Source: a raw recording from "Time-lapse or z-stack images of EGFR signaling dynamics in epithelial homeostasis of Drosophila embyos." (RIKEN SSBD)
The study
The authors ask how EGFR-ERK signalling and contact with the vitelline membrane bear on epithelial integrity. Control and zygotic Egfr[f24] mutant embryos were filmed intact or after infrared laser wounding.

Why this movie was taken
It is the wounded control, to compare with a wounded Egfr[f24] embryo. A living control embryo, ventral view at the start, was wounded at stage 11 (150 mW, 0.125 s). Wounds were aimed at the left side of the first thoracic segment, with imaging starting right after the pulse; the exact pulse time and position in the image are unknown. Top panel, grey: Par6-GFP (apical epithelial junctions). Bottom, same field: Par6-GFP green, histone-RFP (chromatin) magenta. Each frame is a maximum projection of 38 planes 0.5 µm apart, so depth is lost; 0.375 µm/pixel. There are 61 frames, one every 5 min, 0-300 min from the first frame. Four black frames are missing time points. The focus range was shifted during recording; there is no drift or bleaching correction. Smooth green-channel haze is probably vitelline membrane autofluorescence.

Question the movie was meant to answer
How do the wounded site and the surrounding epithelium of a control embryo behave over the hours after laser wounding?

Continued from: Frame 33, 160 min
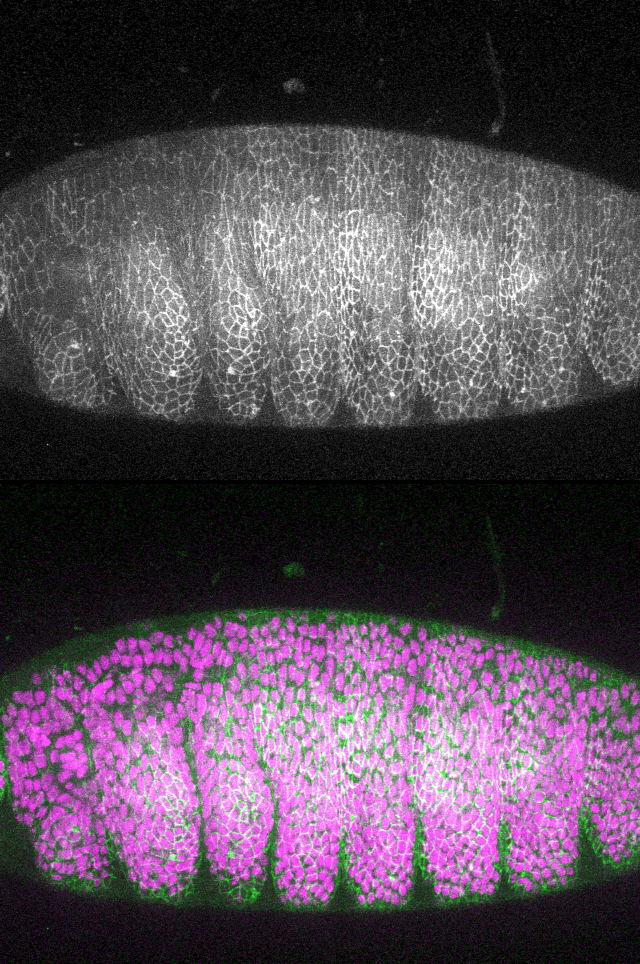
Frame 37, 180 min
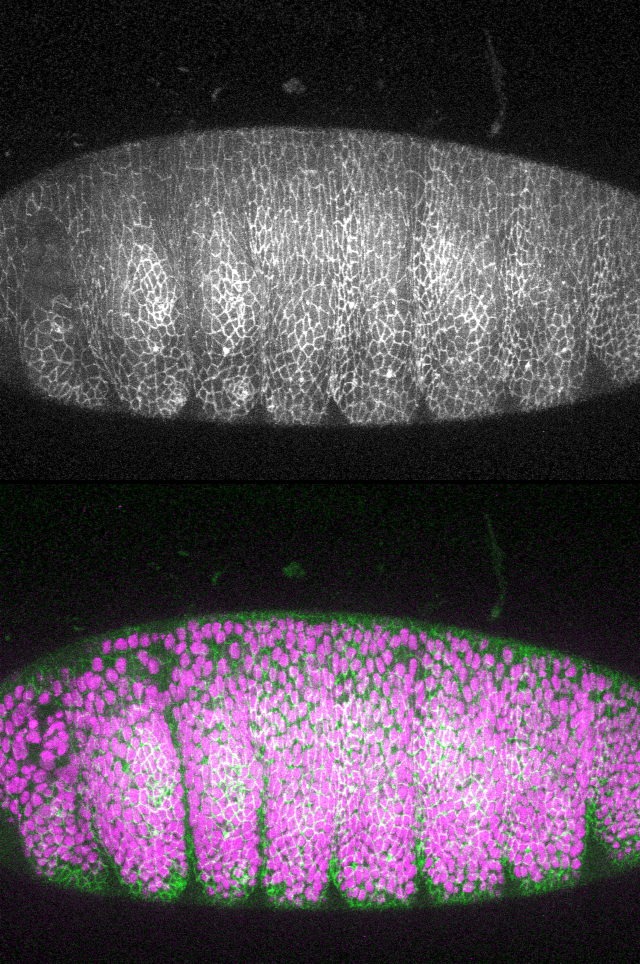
The embryo keeps rolling while the thorax is still drawn forward. Par6-rich spots in T1-T3 and the abdomen shift about 7-10 µm toward the midline side. More lateral tissue comes into view, including concentric cells at the T3 lobe tip. Along the axis, the T1 and T2 spots advance about 6-7 µm, the T3 spot only 2 µm and the abdomen hardly at all, so the stretch has moved from T1 to between T2 and T3.

The candidate wound travels with T1 and is now better defined: an oval without Par6 outlines, roughly 15 by 30 µm, within a more visible junctional network. Its nuclei loosen from their compact cluster and a nucleus-free space opens on the midline side, probably because stretch or damage separates deeper cells, although rolling also changes the view. Without a bright rim or junctions across it, it still looks unsealed after three hours.

The serial spots persist in all three thoracic segments, favouring normal appendage or sensory primordia over a wound response in T1.

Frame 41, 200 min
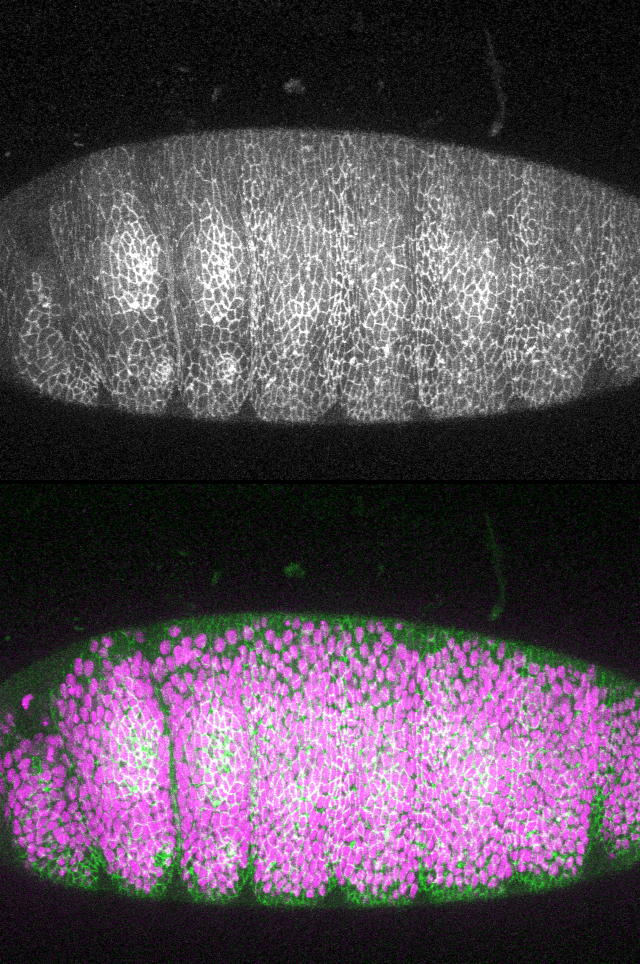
The thorax is still drawn forward while the embryo probably rolls: the T2 and T3 Par6-rich patches shift about 11 µm toward the midline side and 6-8 µm forward, while the abdominal furrows hardly advance. The roll brings into view concentric cell groups at the lateral ends of both T2 and T3. Their repetition suggests normal primordia, probably appendage or sensory.

The candidate wound changes abruptly. Its nuclear cluster is still present at 185 min but mostly gone by 190, leaving a nucleus-free space in T1 with a few nuclei. One is compact, very bright and crescent-shaped by 195 min. It could be mitotic chromatin, but its isolation and lack of visible separation make a dying cell plausible, which weakens my earlier view that the cluster was simply living tissue. The cluster may have sunk or been cleared, but nearby T1 nuclei on the midline side also vanish, so rolling out of the imaged depth probably contributes. The loss is therefore not evidence of repair, and no Par6 network covers the space.

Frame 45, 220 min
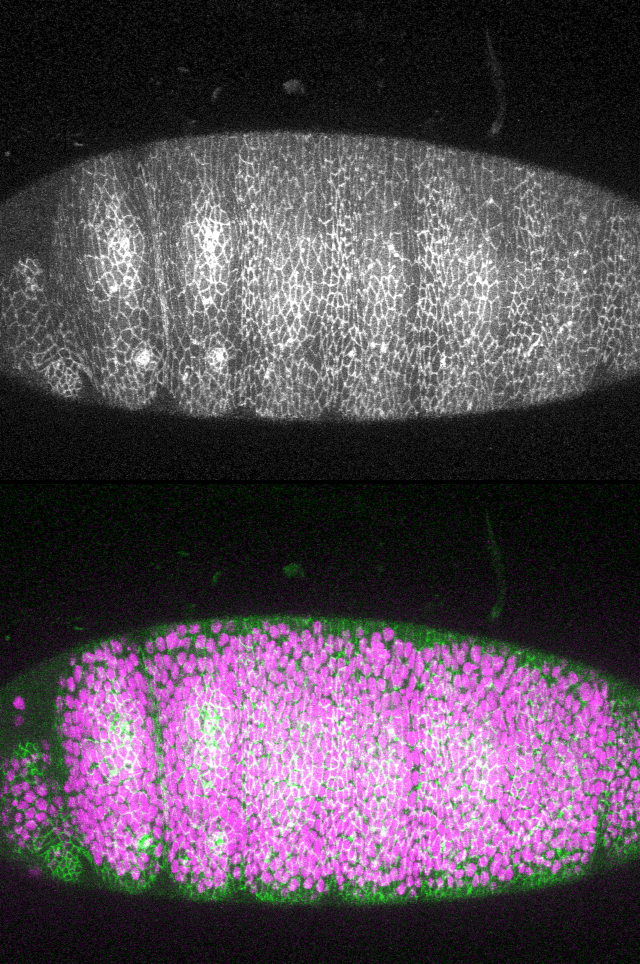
The roll dies away while the thorax is still stretched between T2 and T3. The abdomen shifts only about 2-4 µm toward the midline side and stops by about 210 min. The ventral Par6-rich patches of T2 and T3 still move about 6-7 µm that way, so the thorax now shifts more than the trunk behind it. T2 advances roughly 6 µm and T3 only 4 µm, while the abdomen hardly advances.

Local shaping now stands out. The lateral cell groups in T2 and T3 tighten from open rings into compact Par6 foci, and the ventral patches also concentrate around small, bright centres. Converging apices suggest apical constriction, perhaps as appendage, sensory or other primordia begin to fold inward, though a changing viewing angle could add brightness. A concentric group of small cells also becomes clear at the lateral side of T1, which supports serial patterning rather than a wound response.

The T1 space remains without a Par6 network, and T1 nuclei beside it become sparser. The bright chromatin crescent is replaced by small, rounded bodies with no clear division; fragmentation of a dying cell is plausible, but I cannot confirm that they are the same nucleus. With T1 leaving the imaged depth, repair cannot be judged.

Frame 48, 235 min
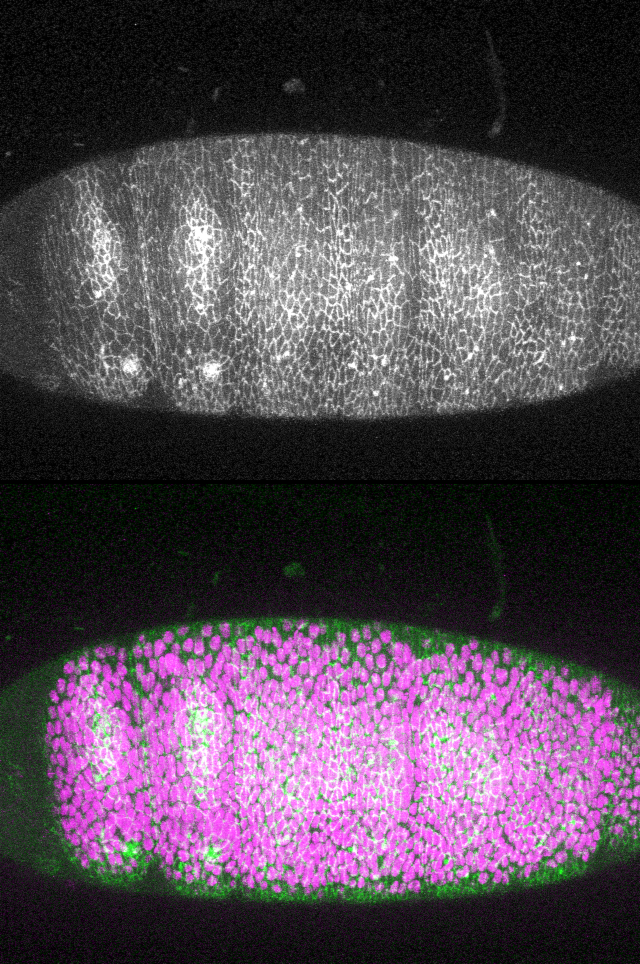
T1 drops away from the imaged layer, while T2 and T3 keep stretching. T1 loses its nuclei before its faint Par6 outlines, as expected if the segment moves deeper: its nuclei lie below the junctions and pass the limit of the stack first. T2 and T3 stay visible, so bleaching cannot explain this. Head movements may be drawing T1 inward, or it may simply follow the egg's curvature. The candidate wound site is no longer observable, and its repair cannot be followed.

The ventral Par6-rich patches advance about 7 µm in T2 and 4 µm in T3 but hardly shift sideways. The abdomen does shift, by about 2-6 µm away from the midline side and on both flanks, so the earlier roll has begun to reverse. The lateral foci move about 3-5 µm the same way and separate from the patches by about 3 µm, suggesting that the thoracic ectoderm also spreads across the axis, perhaps as the flanks begin moving dorsally. The T2 patch also narrows along the body axis. Both lateral foci stay compact, which supports sustained apical constriction. Along the axis the abdomen hardly moves.

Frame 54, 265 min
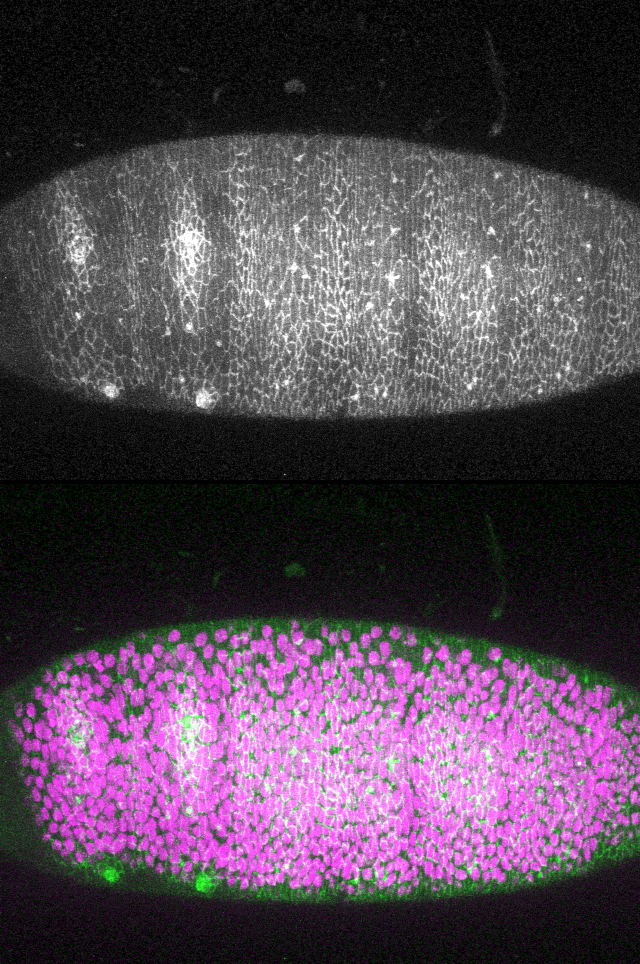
The thoracic flanks now move away from the ventral surface faster, probably as the epidermis spreads dorsally in early dorsal closure. The lateral foci of T2 and T3 move about 9-11 µm toward the margin, while the bright centres of the ventral patches shift only 1-2 µm the same way, so the two separate by nearly a fifth. Rolling adds to this: the abdomen shifts toward the same margin across its whole width, by 3-6 µm on the far flank, 8-9 µm ventrally and 10-12 µm near that margin. A rigid roll alone would move the middle of the visible surface most, so the rise toward the flank supports real stretch. The foci stay compact on reaching the margin; with their T2 and T3 positions, this fits wing and haltere primordia, though no marker shows identity.

The ventral patches become narrower along the body axis. Cells in the anterior abdomen also look more stretched across it, probably because pull from the flanks reaches ventral tissue.

T2 still advances about 9 µm and T3 about 5 µm. Nuclei fill the groove between them and its lateral notch disappears, so this furrow is probably flattening and supplying surface for the stretch.

The anterior nuclear border moves forward with T2, so curvature past a fixed imaging limit no longer explains T1's absence alone. The wound site remains unobservable.

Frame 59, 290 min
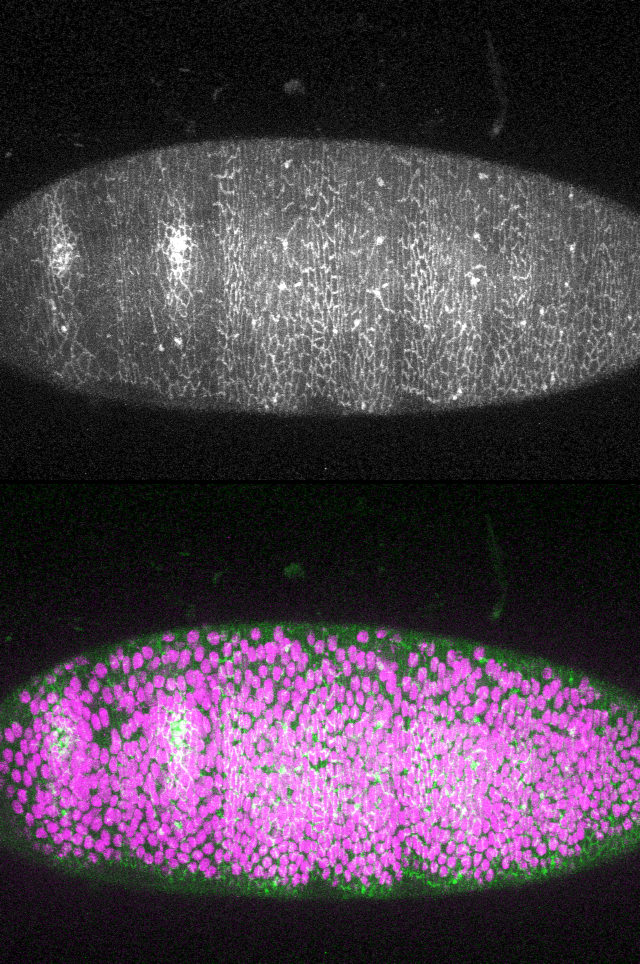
The thoracic and abdominal flanks keep moving away from the ventral surface, as expected if the epidermis is spreading dorsally. The lateral foci of T2 and T3 pass out of view at the margin, fading first in T2 and nearly gone in both by 280 min. A shifting focal range may hasten this, but small Par6-rich spots nearer the ventral patches also move 4-6 µm toward that margin, while the patches move only 1-3 µm. The pull therefore stretches tissue within each segment, and the T3 patch becomes narrower along the axis and more elongated.

The abdomen no longer stays put. Its furrows and Par6-rich spots advance about 4-6 µm, close to T3's 4 µm and T2's 6 µm, so the trunk now moves more as a block beneath the stationary eggshell. Behind the T2 patch, a nucleus-free gap opens between elongated nuclei, probably as cells spread or the former furrow region thins or sinks; no tear is evident.

The wound site remains unobservable.

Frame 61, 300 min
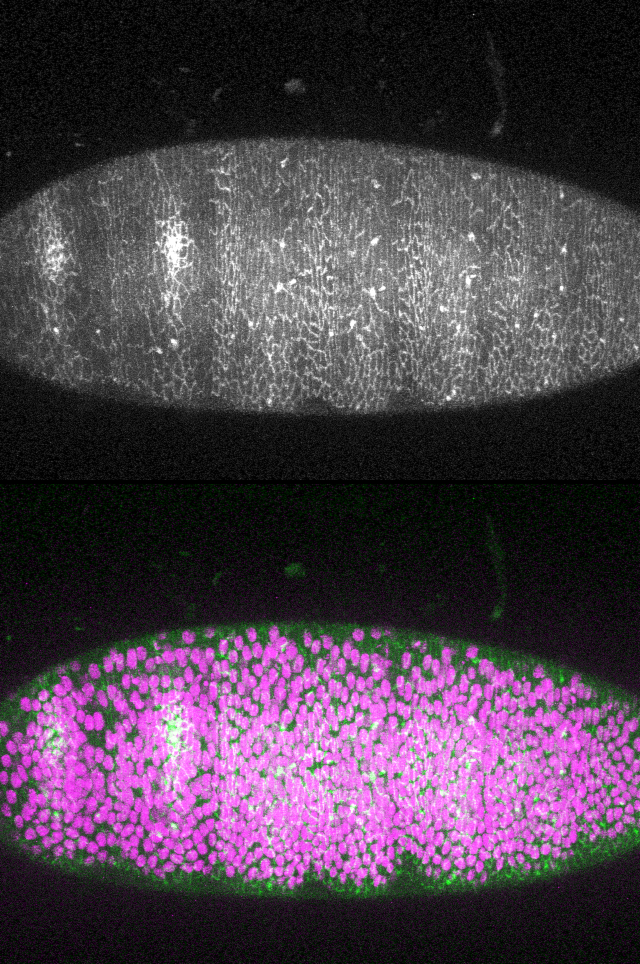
The ectoderm between T2 and T3 is still being stretched while the abdomen only creeps forward. The T2 Par6-rich patch advances about 3 µm, the T3 patch about 1 µm and the abdominal spots about 1.5-2 µm, so the trunk is no longer moving quite as a block. Pull from the head or anterior thorax probably continues. The nucleus-free gap behind T2 persists without clearly enlarging, which favours thinned or sunken furrow tissue over a spreading tear.

At one abdominal flank, two successive notches deepen in the nuclear layer, roughly one segment apart. These probably mark segmental grooves folding inward as the flank spreads dorsally, although tissue leaving the imaged depth could exaggerate them.

The ventral abdominal Par6 network remains continuous five hours after wounding, so I see no spreading epithelial breakdown. The candidate T1 wound never visibly resealed before leaving view; its final outcome, and even its identity as the laser wound, stay unproven.

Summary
The ventral ectoderm is one junction-sealed sheet that must stay closed while the body is reshaped; Par6-GFP outlines its apices and histone-RFP its nuclei. At 0 min it is mostly continuous, with a probable salivary placode constricting and a Par6-poor patch nearby, my candidate wound. A wave of cell division passes through the trunk, strongest around 10-20 min, and leaves smaller cells behind. The sheet slides forward from the start, at first evenly; from about 35 to 105 min germ band retraction probably drives it. Segments shorten, strongest progressively further back, furrows deepen, and cells narrow across the body axis. By 125 min compression has given way to stretch, probably from head movements, as the gnathal lobe and T1 advance while the posterior trunk nearly stops. From about 145 to 210 min the embryo rolls, bringing serial Par6-rich patches and lateral foci into view in the thorax. T1 leaves the imaged layer by 235 min. Afterwards the roll partly reverses and the flanks spread away from the ventral side, probably as dorsal closure begins, while T2 and T3 keep separating. The abdominal network stays continuous to 300 min.

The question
The movie answers partly. The surrounding epithelium is the clear part: it divides, keeps its junctions, folds, shortens and stretches without spreading breakdown (0, 75, 125, 220 and 300 min). The wound is not seen to heal. The Par6-poor patch first widens, from about 15 µm along the axis at 15 min to 22 µm at 40-50 min, roughly doubling in area while the tissue beside it is not stretched. It then narrows to about 13-15 µm by 85 min, roughly in step with its compressed segment, stops narrowing when compression eases, and measures about 15 by 30 µm at 180 min. It never shows a continuous bright Par6 rim or a restored junctional network, and T1 leaves view by 235 min, so the final outcome is unknown. Its identity as the wound rests on position and persistence, and is strengthened by the wounded Egfr mutant movie, where a similar Par6-poor patch lies at the corresponding place behind the placode. Par6 cannot report an actin cable.

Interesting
1. The candidate wound enlarged before it narrowed, and held a nuclear cluster with a clear margin until about 185 min, mostly lost by 190. A short Par6 chevron inside kept its shape while the gap grew. Recoil of the edges or delayed loss of damaged cells could explain the growth, deeper neural cells the cluster, and rolling its loss. I am fairly sure of the enlargement, unsure of its cause. Mark the wounded cells by photoconversion, with membrane, myosin, neuroblast and caspase reporters and full depth.

2. T1 and the gnathal lobe pulled forward after retraction waned, and T2 and T3 separated until 300 min. Head movements may stretch the thorax, or a weakened T1 may yield. I am fairly sure of the stretch, unsure of its cause. Compare intact controls, and cut tissue between head and T1 while measuring recoil.

3. Ventral Par6-rich patches and compact lateral foci repeat in T2 and T3, and the two separate after 220 min. They may be leg or sensory and wing or haltere primordia that constrict while resisting stretch. I am confident of the pattern, moderately of identity. Test with Distal-less, Snail or Vestigial reporters and myosin imaging.

